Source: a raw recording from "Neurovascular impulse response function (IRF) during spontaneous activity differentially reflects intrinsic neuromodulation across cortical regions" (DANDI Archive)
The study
The authors image the dorsal cortex of awake, head-fixed mice through a wide-field microscope during spontaneous activity, and ask whether the coupling between neuronal activity and blood vessels depends on neuromodulation and arousal, and differs across cortical regions.

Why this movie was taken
It is one of many resting recordings, not chosen for what it shows; it may be uneventful. Male Thy1-jRGECO1a mouse, probably Thy1_293 with an acetylcholine sensor; the file says Thy1_280 with GRAB_NE, but labels seem swapped, so behaviour traces are omitted. One hemisphere, front up, midline right; single cells are not resolved. Panels, left to right, same field, brighter meaning more: neuronal calcium (jRGECO1a, -5.9 to +9.0% dF/F); acetylcholine (GRAB-ACh, -8.4 to +20.9% dF/F); total hemoglobin change (blood volume, -2.4 to +1.8 uM); deoxyhemoglobin change (-4.0 to +5.2 uM). No stimulus. Clip 0 to 37.4 s, 188 frames, about 0.2 s apart, each averaging two originals, lightly smoothed; no added motion or bleaching correction. Black is outside the mask. Ruler-straight lines are not tissue; vessel outlines or dimming in panels 1-2 can be artefacts. Spatial scale not recorded.

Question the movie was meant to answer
How do spontaneous calcium, acetylcholine and hemoglobin signals vary over time and across the cortex, and how do they relate to one another?

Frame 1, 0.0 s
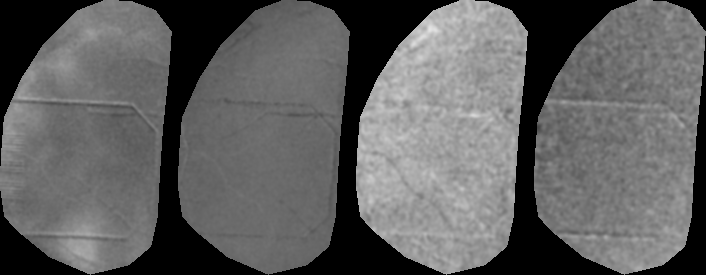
This is one hemisphere of an awake mouse's dorsal cortex. Excitatory neurons, mostly pyramidal cells, carry jRGECO1a under Thy1, so calcium reports their pooled spiking and dendritic and neuropil activity. Acetylcholine probably comes mainly from basal forebrain axons, whose release in other studies rises with arousal and movement; GRAB-ACh reports it outside the cells. Active neurons, astrocytes and neuromodulators act on arteriolar smooth muscle. Typically, local firing is followed about a second later by dilation: total hemoglobin rises, while deoxyhemoglobin falls as inflow outpaces oxygen use. With no stimulus, the recording asks how closely these signals follow one another, and whether the link varies with region and cholinergic state.

At the start, the cortex appears to be in a quiet, regionally patchy state. Neurons are modestly more active in anterolateral cortex, along the lateral edge and in a posterior patch, probably visual cortex, than in the central and medial areas. Acetylcholine is nearly uniform and only about 2% above its reference level, so no cholinergic surge is under way. Blood volume and deoxyhemoglobin sit near their reference levels, with no clear hemodynamic counterpart to the calcium patches. Vessels may not have responded yet, or the activity may be too weak; one frame cannot tell.

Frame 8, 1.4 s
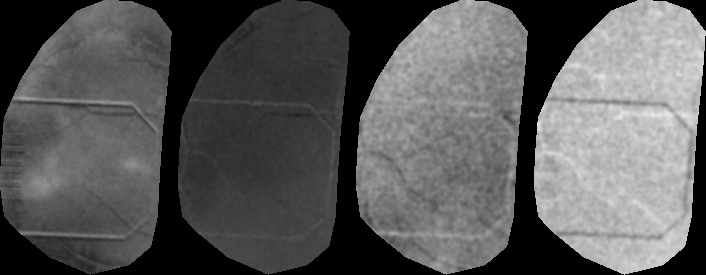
The cortex is settling into lower cholinergic tone while neuronal activity moves from one region to another. Calcium fades from the frontal, anterolateral and posterior areas and becomes concentrated by 1.0-1.4 s in a posterolateral patch, probably somatosensory, and a smaller medial one, perhaps retrosplenial or medial parietal. Such paired patches could reflect corticocortical connections or shared thalamic drive. Rising deoxyhemoglobin, which absorbs the fluorescence, probably deepens the vessel-edged calcium dips.

Acetylcholine falls steadily and almost uniformly, from about 2% above reference to 4% below, as expected if diffuse basal forebrain input is waning.

Deoxyhemoglobin climbs across the whole hemisphere. Blood volume falls by about 0.8 s and partly recovers, mainly in frontal and anterolateral cortex, where neurons were most active at 0.2-0.6 s. That is the place and roughly one-second delay expected of local neurovascular coupling. The underlying fall in inflow is hemispheric, so it probably reflects earlier activity or falling arousal; the new posterolateral and medial patches are too recent to have a vascular counterpart.

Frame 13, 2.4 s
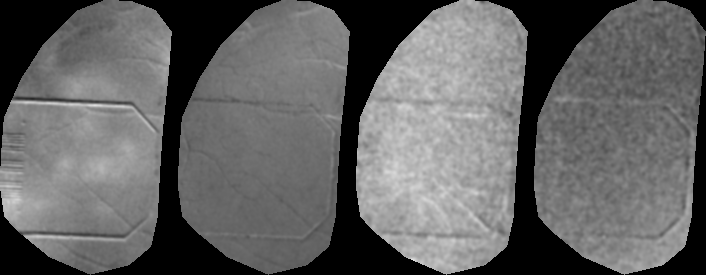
The cortex reverses course: acetylcholine rises, and blood inflow appears to recover. GRAB-ACh brightens almost uniformly from about 1.6 s, suggesting that diffuse basal forebrain input is strengthening and the earlier cholinergic dip was brief. Calcium leaves the posterolateral patch for several central and medial patches, probably in somatosensory and parietal cortex, with another band farther forward by 2.4 s. Neuronal activity therefore stays regional while acetylcholine changes broadly.

Blood volume climbs from about 2.0 s, most clearly in posterolateral and central cortex, where branching surface vessels stand out. The posterolateral rise overlies the patch that fired at 1.0-1.4 s, so local activity probably steered this part of the dilation about a second later; the newest patches have had no time to do so. Deoxyhemoglobin then drops steeply across the hemisphere, furthest anteriorly, as dilation brings in oxygenated blood.

The deoxyhemoglobin drop is fast and large for the small volume rise, so an optical effect may contribute. Acetylcholine turns up before the main volume rise, but volume had already begun to recover before acetylcholine reached its low, so its lead is not clear and does not show that it drives the vessels.

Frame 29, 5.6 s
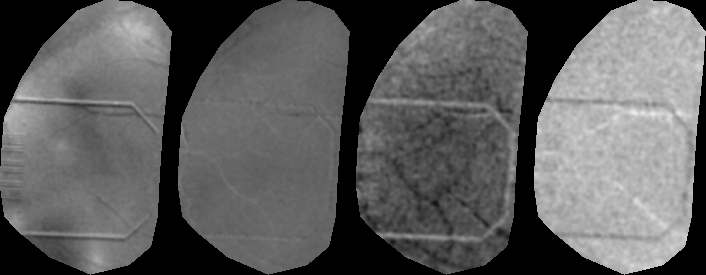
Neurons fire a strong synchronous burst as the cortical vasculature completes a dilation and swings into constriction. Calcium builds at 2.6 s and peaks at 2.8 s, most strongly in centromedial cortex, rising about 7% there, then is largely spent by 3.2 s. Blood volume peaks across the hemisphere near 2.8-3.0 s, too soon for the burst to have started it, while deoxyhemoglobin bottoms near 3.2 s, as expected from a surge of oxygenated blood. About a second after the burst, centromedial cortex keeps more blood than its surroundings, as expected of local neurovascular coupling.

Volume then falls, most deeply in central and posteromedial cortex by 5.4-5.6 s. Branching surface vessels darken there by 4.6 s without a clear deoxyhemoglobin counterpart, so they are probably narrowing arteries. Deoxyhemoglobin climbs more slowly, and by 5.6 s stands out in vessels that were depleted at 3.0 s, probably veins.

Acetylcholine climbs on after the volume peak, reaching its height near 4.0-4.4 s, then declines. Vessels turn about a second before it, so it does not set this constriction's start; arousal could drive both.

Neuronal activity shifts to anterolateral cortex at 4.2-5.0 s, where blood loss then becomes shallowest, and by 5.6 s to frontomedial, probably secondary motor, and posterior patches.

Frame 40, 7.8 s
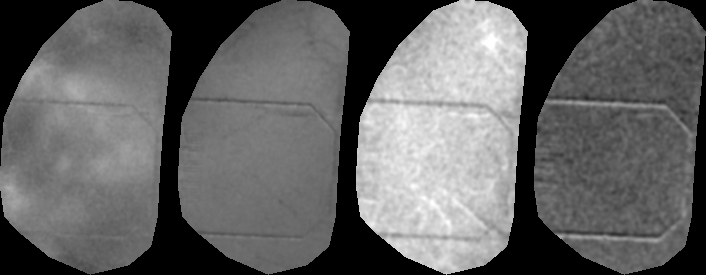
The cortical vasculature swings back from constriction to dilation, giving a second cycle about five seconds after the first. Blood volume climbs from about 5.8-6.0 s, laterally first, and becomes high across the hemisphere by 7.8 s. Deoxyhemoglobin peaks near 6.4 s, then plunges, as fresh oxygenated blood washes it out. The diagonal posteromedial vessel fills with deoxyhemoglobin at 5.6-6.4 s, so it is probably a vein.

This time the vessels turn first: acetylcholine keeps falling until about 6.8-7.0 s, so its rise cannot have started this dilation. Vasomotion or another arousal signal may pace the vessels.

Frontomedial cortex, active at 5.6 s and again at 6.4 s, gains a focal blood-volume increase from 7.0 s to 7.8 s, about a second behind, and the lateral lead follows lateral activity near 5.2 s. Both fit local neurovascular coupling riding on the hemispheric swing.

Calcium drops deeply across most of the hemisphere at 6.2 s, rebounds at 6.4 s and drops again at 6.6-6.8 s, then returns in anterolateral, central and posterolateral patches. Deoxyhemoglobin absorption deepens the level, as dark venous outlines show, but it is highest during the rebound, so the rapid swings are probably neuronal: brief synchronous silences, which low cholinergic tone may favour.

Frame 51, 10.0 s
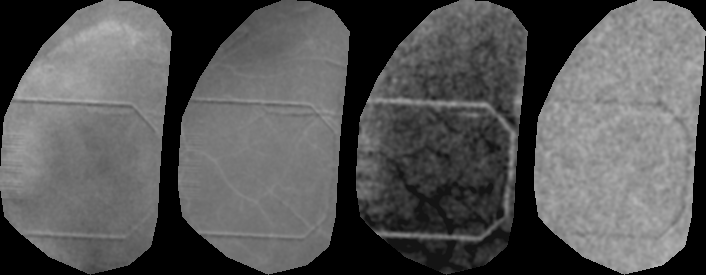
The cortex swings into a second, slightly deeper constriction while neurons and acetylcholine are elevated. Blood volume peaks near 8.0 s, about five seconds after the last peak, then collapses by 9.6-10.0 s. The branching posteromedial vessels darken most without matching deoxyhemoglobin loss, as expected of constricting arteries. A neighbouring diagonal vessel stays blood-rich until 8.8 s and low in deoxyhemoglobin until about 9.2 s, so it is probably a vein draining the earlier oxygenated surge. Deoxyhemoglobin then rises everywhere as inflow slows.

Calcium loses its scattered patches by 8.6 s, becoming broadly raised with a frontal-anterolateral band. Blood volume falls least in frontal and anterolateral cortex and most posteriorly, matching where neurons were more and less active about a second before. Local dilation therefore probably offsets part of a constriction that is otherwise hemispheric.

Acetylcholine climbs until about 9.2-9.6 s, weakening frontally, so it peaks after the vessels turn and does not prevent constriction. Noradrenaline or intrinsic vasomotion could drive that. Bright arterial outlines in GRAB-ACh suggest reduced hemoglobin absorption inflates part of its late signal.

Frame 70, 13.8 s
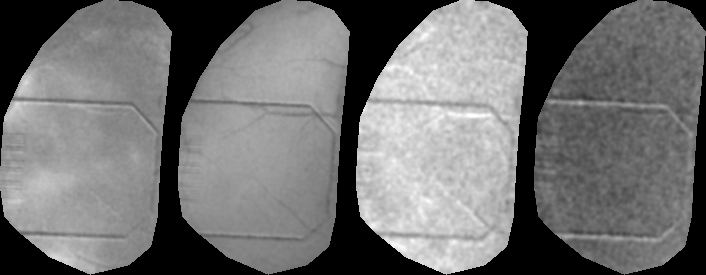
The cortex reverses its deep constriction even as cholinergic tone falls. By 10.6 s deoxyhemoglobin peaks, filling the diagonal vein and a branching vessel farther forward, while GRAB-ACh dims broadly. Blood volume then rises steeply to a peak near 11.4 s, mostly laterally and anterolaterally, with acetylcholine still low. Frontal and anterolateral neurons were the more active at 10.0-10.2 s, so local coupling probably set much of that order, although the rise itself is hemispheric. The vein turns blood-rich and deoxyhemoglobin-poor by 12.0 s, consistent with delayed drainage of the oxygenated surge.

A weaker constriction follows by 12.6-12.8 s, darkening tortuous posteromedial vessels, probably arteries. The cortex dilates again by 13.8 s, so the five-second rhythm does not persist. This time acetylcholine rises first, from about 12.4 s, so its relation to dilation is inconsistent.

Calcium drops around 10.6-11.0 s, but dark venous outlines suggest hemoglobin absorption exaggerates the fall. Anterolateral and posterior neurons are active by 11.4 s; by 13.2 s anterolateral, central and posterior groups activate, and posterolateral cortex follows by 13.8 s, while the vascular rise remains widespread.

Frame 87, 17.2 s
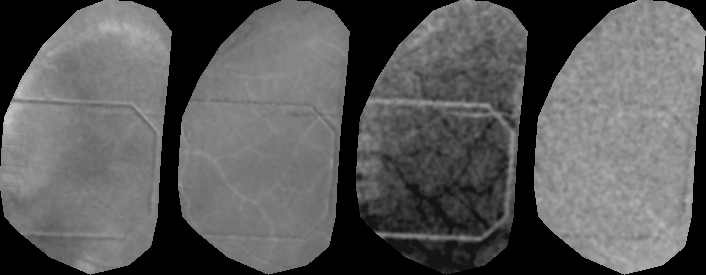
Acetylcholine reaches a broad high while the vessels slide from dilation into a deep constriction in two steps. Blood volume peaks near 14.0 s and falls by 15.6 s, recovers only partly at 16.2 s, then drops steeply by 17.2 s. The branching posterior and posteromedial vessels are blood-poor from about 15 s and darkest at 17.0-17.2 s, without matching deoxyhemoglobin, as expected of constricting arteries. Deoxyhemoglobin is lowest near 14.2-14.4 s, stays slightly low until 16.6 s, then rises everywhere as inflow slows.

GRAB-ACh climbs to about 11% near 14.6-15.2 s, after the volume peak, and holds near that level to 15.8 s before falling to about 4% by 17.2 s. Blood loss should brighten the sensor, as it does along the arteries, so the fall is probably a real drop in release as basal forebrain drive wanes. It is lowest posteriorly throughout.

Neurons are broadly active at 14.0-14.2 s, leave a medial patch at 14.4 s for a frontal-anterolateral band at 15.2-15.6 s, then lateral and frontal areas, while posterior cortex quiets. About a second behind, frontal and anterolateral cortex keeps its blood while posterior cortex loses the most. Local neurovascular coupling is thus clear in the regional pattern, even though total volume falls.

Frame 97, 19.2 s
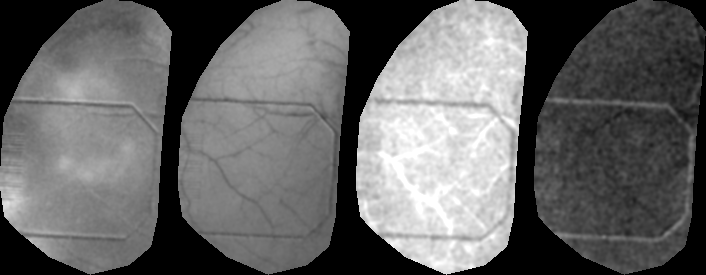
The cortical arteries swing from constriction to a strong dilation, and this time the order of filling is visible. Blood volume stays low until about 17.6-17.8 s, with arteries blood-poor and bright in GRAB-ACh, and deoxyhemoglobin climbs to a peak near 18.2-18.4 s as slow inflow lets oxygen be drawn down. The branching arteries fill by 18.8 s, and the surrounding tissue brightens strongly by 19.2 s. The diagonal vein stays deoxyhemoglobin-rich until 18.8 s, then clears as deoxyhemoglobin plunges.

Acetylcholine bottoms near 17.8 s and rises by 18.2 s, roughly alongside blood volume, so a shared arousal drive is plausible but neither clearly leads. Hemoglobin in the filled arteries now darkens their GRAB-ACh outlines, probably masking some of the rise.

Neurons shift from frontomedial and posterior patches at 17.8 s to central, then also anterolateral cortex. By 19.0 s the volume increase is greatest in posterior and central cortex and least in the frontal and anterolateral areas whose calcium had dipped at 18.0 s, as local coupling would predict. Yet even the quieter cortex gains blood, so local activity only shapes a dilation that spans the hemisphere.

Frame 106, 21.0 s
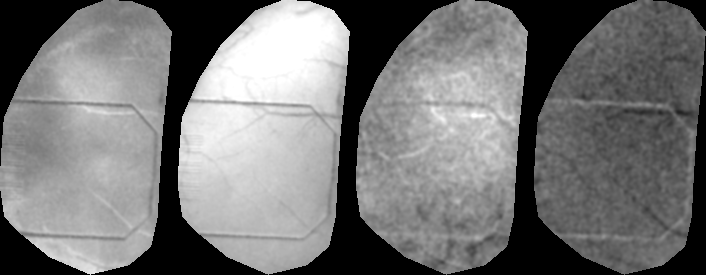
Neurons in central and medial cortex fire a strong synchronous burst as acetylcholine surges and the dilation ends. Calcium builds anterolaterally and centrally by 19.6 s, erupts at 20.0 s across a centromedial-to-anterolateral territory, is raised across the hemisphere at 20.2-20.8 s, then fades. GRAB-ACh starts rising just before the burst and triples to about 15% by 21.0 s, more frontally, where it reaches the top of the displayed range; an arousal shift, perhaps movement, could drive both. Falling hemoglobin absorption may inflate the rise, but it spans tissue between vessels.

Blood volume stays high until 19.6 s, then falls, with posterior arteries losing their filling first. Central and medial cortex retains more blood at 20.8-21.0 s, about a second after the burst and over much of the same territory. This is the clearest local neurovascular response so far, opposing a broader constriction despite rising acetylcholine.

Deoxyhemoglobin bottoms near 19.8-20.0 s and rebounds as inflow slows, while the diagonal vein stays oxygen-rich until about 20.8 s, still draining the earlier surge.

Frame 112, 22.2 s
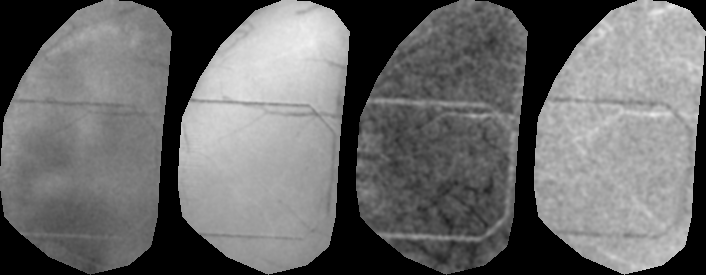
Acetylcholine wanes and the constriction spreads across the hemisphere, reaching the recently active centromedial cortex last. GRAB-ACh peaks around 21.0-21.2 s, then dims everywhere while staying highest frontally. Falling blood volume should brighten the sensor, so this is probably a real drop in release. Posterior cortex has already lost blood, frontal and lateral cortex turn negative next, and medial cortex stays above reference until about 21.4 s, then falls fast.

Earlier constrictions spared frontal and lateral cortex when neurons there were active, so this changed order supports a local dilation tied to the centromedial burst. The bright transverse vessel crossing that territory is low in deoxyhemoglobin until 21.4 s and rich in it by 22.2 s, so it is probably a vein draining the earlier surge; the tissue around it also holds blood.

Deoxyhemoglobin climbs steadily as inflow slows, and by 22.2 s the posteromedial arteries are again blood-poor. Neuronal activity subsides, most posteriorly, leaving weak central, posterolateral and frontal patches.

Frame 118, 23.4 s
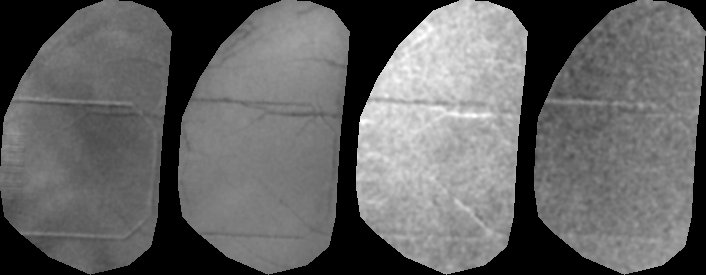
The cortical vasculature dilates again, about four seconds after the last peak, while acetylcholine is still falling. Blood volume begins to climb at 22.4-22.6 s in lateral and frontal cortex and is high nearly everywhere by 23.2 s; posteromedial arteries are the last to lose their blood-poor outlines. Frontal and anterolateral neurons were slightly the more active at 22.0-22.4 s and posterior ones the quietest, so local coupling about a second later probably contributes to this order.

Deoxyhemoglobin stays high until about 22.8 s, then drops steeply, earliest anterolaterally, as fresh inflow washes it out. The transverse and diagonal veins remain deoxyhemoglobin-rich until about 23.2 s, then clear while blood-rich, as expected of delayed drainage.

GRAB-ACh dims before blood volume rises, so the decline is probably real, though hemoglobin absorption may deepen it later. The acetylcholine peak near 21 s could act after a delay of about two seconds, but vasomotion explains the timing equally well.

Neuronal activity is weak overall and moves from central and medial patches to posterolateral cortex by 23.2 s. It can shape the regional pattern, but it is too small and local to explain a dilation of the whole hemisphere.

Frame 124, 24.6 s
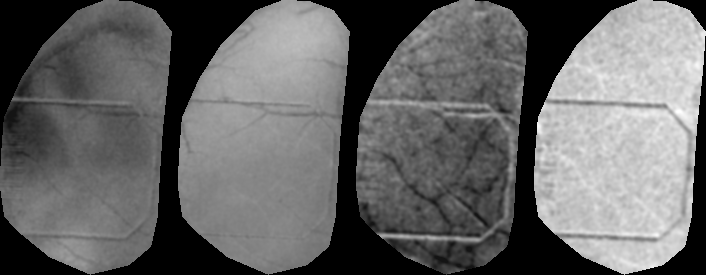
The vasculature turns from a brief dilation into a hemisphere-wide constriction, and acetylcholine recovers only after it is under way. Blood volume is already falling by 23.6 s; posterior and posteromedial arteries darken by 24.0 s, central branches follow, and frontal cortex dims last. Deoxyhemoglobin climbs everywhere by 24.6 s, faintly outlining the diagonal vein, as expected when inflow slows while oxygen use continues.

Neurons activate posterolaterally at 23.6 s, then frontally and anterolaterally at 23.8 s, and these regions keep slightly more blood as the constriction deepens. Frontal and central calcium drops sharply at 24.0 s while lateral cortex stays active, and rebounds within 0.2 s, perhaps brief synchronous silence under low cholinergic tone. Lateral cortex dims by 24.6 s. The constriction precedes these drops, so they did not start it.

GRAB-ACh falls to about 2% at 24.0 s, then jumps to nearly 7% by 24.4 s, most frontally, as calcium rebounds. Rising deoxyhemoglobin should dim the sensor and the calcium step is too small for crosstalk to account for the jump, so it is probably a real pulse of release. A brief arousal could wake both neurons and cholinergic axons.

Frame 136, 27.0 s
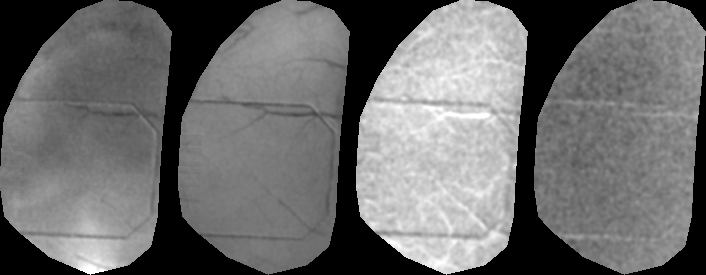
The vasculature recovers in two steps, ending in a strong dilation, while cholinergic tone dips and then partly returns. Blood volume partly recovers by 25.4 s and deoxyhemoglobin falls through 25.8 s, but volume dips at 26.0-26.2 s and deoxyhemoglobin rebounds to 26.4 s before a hemisphere-wide filling that peaks at 27.0 s. Short posteromedial arteries are faintly blood-rich by 25.8-26.2 s, while a longer posterior branch stays blood-poor until about 26.6 s. Posterior cortex thus leads, the reverse of the earlier order, about a second after neurons there were the more active ones at 24.8-25.2 s; the filling order seems to follow local activity. Deoxyhemoglobin then plunges by 27.0 s, as expected of fresh inflow.

GRAB-ACh fades from about 25.0 s to 1% at 26.0 s, so the release at 24.4 s was brief. It steps up to nearly 4% at 26.2 s, together with a central calcium burst, and stays near 4% as the vessels fill. Its step comes just before the final filling, but vasomotion fits too.

Neurons brighten across central and anterolateral cortex at 26.2 s, quiet by 26.6 s, then activate posteriorly, probably in visual cortex. The central burst may boost the dilation, but the response extends well beyond it.

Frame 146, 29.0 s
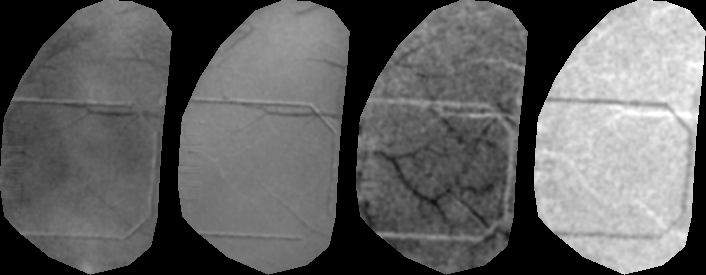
The vasculature swings from dilation into another hemisphere-wide constriction, and a strong neuronal burst at the front does not stop it. Blood volume is still high at 27.4 s, then falls by 28.0 s; by 28.4 s the long posterior artery and its posteromedial neighbours are blood-poor. Deoxyhemoglobin bottoms near 27.6 s and climbs to a high by 29.0 s as inflow slows. The transverse and diagonal veins follow later: oxygen-rich at 27.4-28.0 s, deoxyhemoglobin-rich by 29.0 s. A faint deoxyhemoglobin line also runs along the constricted artery, so a companion vein or some optical crosstalk is likely.

Neuronal activity leaves posterior cortex and flashes along the frontal edge at 28.0 s, pauses at 28.2 s while posterolateral cortex is quiet, then erupts more strongly across frontal and lateral cortex at 28.4 s and reaches most of the hemisphere by 28.6 s. It is low again by 28.8-29.0 s, too recent to judge any local dilation.

GRAB-ACh holds near 4-5% through 27.6 s, dips to 2% at 28.2 s, then rebounds to above 5% by 28.6 s, most frontally, as the neurons burst. Deoxyhemoglobin is rising then, which should dim the sensor, so a real pulse of release accompanying the burst is likely, although blood loss may inflate it.

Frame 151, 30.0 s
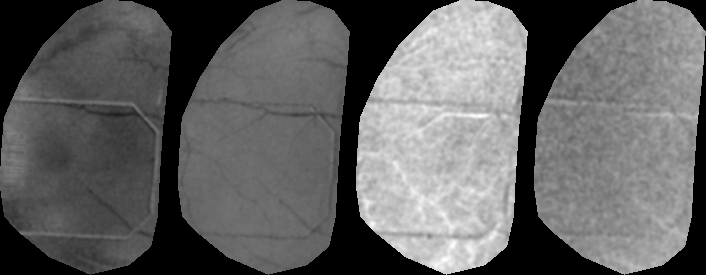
The vasculature swings rapidly from constriction into a hemisphere-wide dilation, about a second after the frontal and lateral neuronal burst. Blood volume is rising by 29.2 s, with frontal and lateral cortex ahead and centromedial cortex lagging until about 29.6 s. That timing and order fit a delayed neurovascular response to the burst, which favoured the same regions. The dilation then extends far beyond them, so a shared signal such as vasomotion or arousal probably carries the rest. Short posteromedial arteries fill by 29.8 s and the long posterior artery by 30.0 s, as in the previous dilation.

Deoxyhemoglobin stays high until about 29.6 s, then drops steeply as fresh inflow arrives. The diagonal vein is still deoxyhemoglobin-rich at 29.8 s, and the transverse vein faintly so at 30.0 s, consistent with delayed drainage.

GRAB-ACh dims as blood volume rises, so hemoglobin absorption may exaggerate waning release. A central-anterolateral neuronal patch at 29.2 s is brief; calcium then falls frontally and centromedially, leaving lateral activity.

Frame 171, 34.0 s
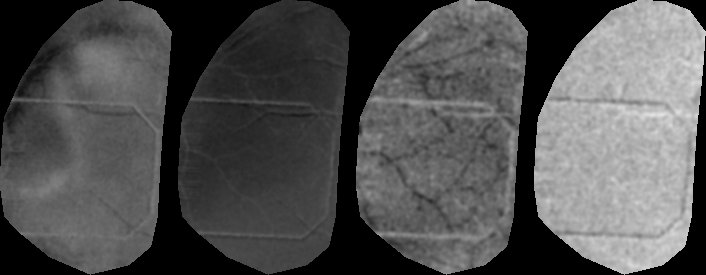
Cholinergic tone sinks as cortical neurons fall into large regional swings and the vessels constrict twice. GRAB-ACh drops by 30.6-31.6 s, steps up by nearly 4% at 31.8-32.0 s, then falls to a low by 33.2-34.0 s. Blood loss should brighten the sensor, as it does along arteries, so this last tissue-wide fall probably reflects waning release.

Frontal and anterolateral neurons fire a brief synchronous burst at 30.8 s, go quiet with central cortex at 31.4 s, recover at 31.6-31.8 s as acetylcholine steps up, and quiet again at 33.4-33.6 s while lateral cortex is active. By 34.0 s the pattern reverses: a frontal patch fires and lateral cortex is quiet inside an active rim. These territories ignore vessel outlines, so they probably reflect synchronized silent and active states, which low acetylcholine favours in other studies.

Blood volume falls from its 30.0-s peak to a low by 31.6 s, darkening posteromedial arteries first and sparing frontal and anterolateral cortex about a second after the burst. It partly recovers at 32.6 s, then drops across the hemisphere by 34.0 s, including frontal arterial branches after the frontal silence. Local activity thus tilts each broader constriction. Deoxyhemoglobin is low at 30.4 s and rises with each constriction; the diagonal vein turns from oxygen-rich to deoxyhemoglobin-rich by 32.0 s.

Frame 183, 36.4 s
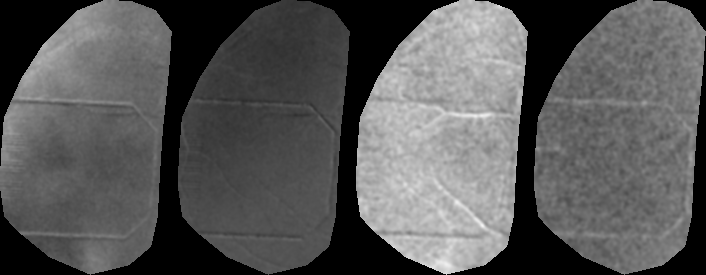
Lateral cortex switches from silence to a strong synchronous burst, and a broad dilation follows. Lateral neurons activate from 34.4 s while frontal calcium falls steeply, then erupt at 35.2 s across the territory silent at 34.0 s, before quieting by 35.6 s. This supports alternating silent and active states; the burst may reflect rebound firing or thalamic input.

Acetylcholine reaches the low of the clip at 35.0 s, about 8% below reference and at the floor of the displayed range frontally. It then steps up with the burst, gaining more than 4% by 35.4 s and recovering to about 1% below reference by 36.0 s. Blood volume is not high at the low, so absorption is unlikely to explain it; a brief arousal could recruit both cholinergic axons and cortical neurons.

Blood volume partly recovers at 34.4 s, before the burst, dips at 35.6 s, then rises strongly at 36.0 s, with posterolateral and lateral cortex ahead of centromedial. Deoxyhemoglobin plunges by 36.4 s, falling earlier centrolaterally. The roughly one-second delay and overlap fit neurovascular coupling, while the hemispheric spread points to vasomotion or arousal as well. The transverse and diagonal veins are blood-rich and no longer stand out in deoxyhemoglobin, as expected from oxygenated drainage.

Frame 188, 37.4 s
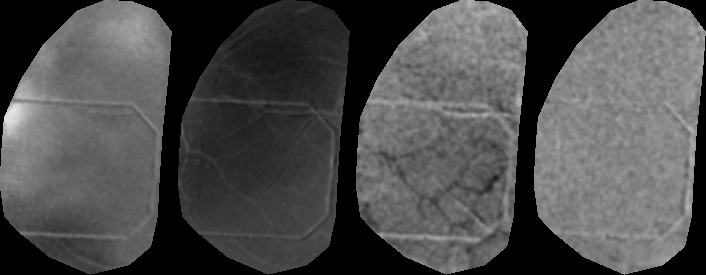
The vasculature turns from dilation into constriction, ending the broad filling that followed the 35.2 s lateral burst. Blood volume starts falling by 36.8 s; short posteromedial arteries darken first at 37.0 s, and by 37.4 s their narrowing outlines link with the longer posterior and central branches. The transverse and diagonal veins stay blood-rich. The diagonal vein is faintly poor in deoxyhemoglobin at 36.6-37.0 s, consistent with oxygenated drainage, before deoxyhemoglobin rises everywhere as inflow slows.

GRAB-ACh dims, most frontally, although blood loss brightens its arterial outlines, so cholinergic release is probably waning again. Neuronal activity moves from posterior and lateral cortex to a frontomedial patch and the lateral edge by 37.2 s, too late for any vascular response to be judged.

Across the clip, acetylcholine and hemoglobin swing mainly as a hemisphere while calcium keeps a strong regional pattern. Regional blood volume follows regional calcium by about 0.8-1.0 s nearly throughout, so local coupling is real but small beside the hemispheric swing. Acetylcholine tends to peak about a second after the vessels rather than before, so vasomotion or another arousal signal probably contributes to that shared swing.

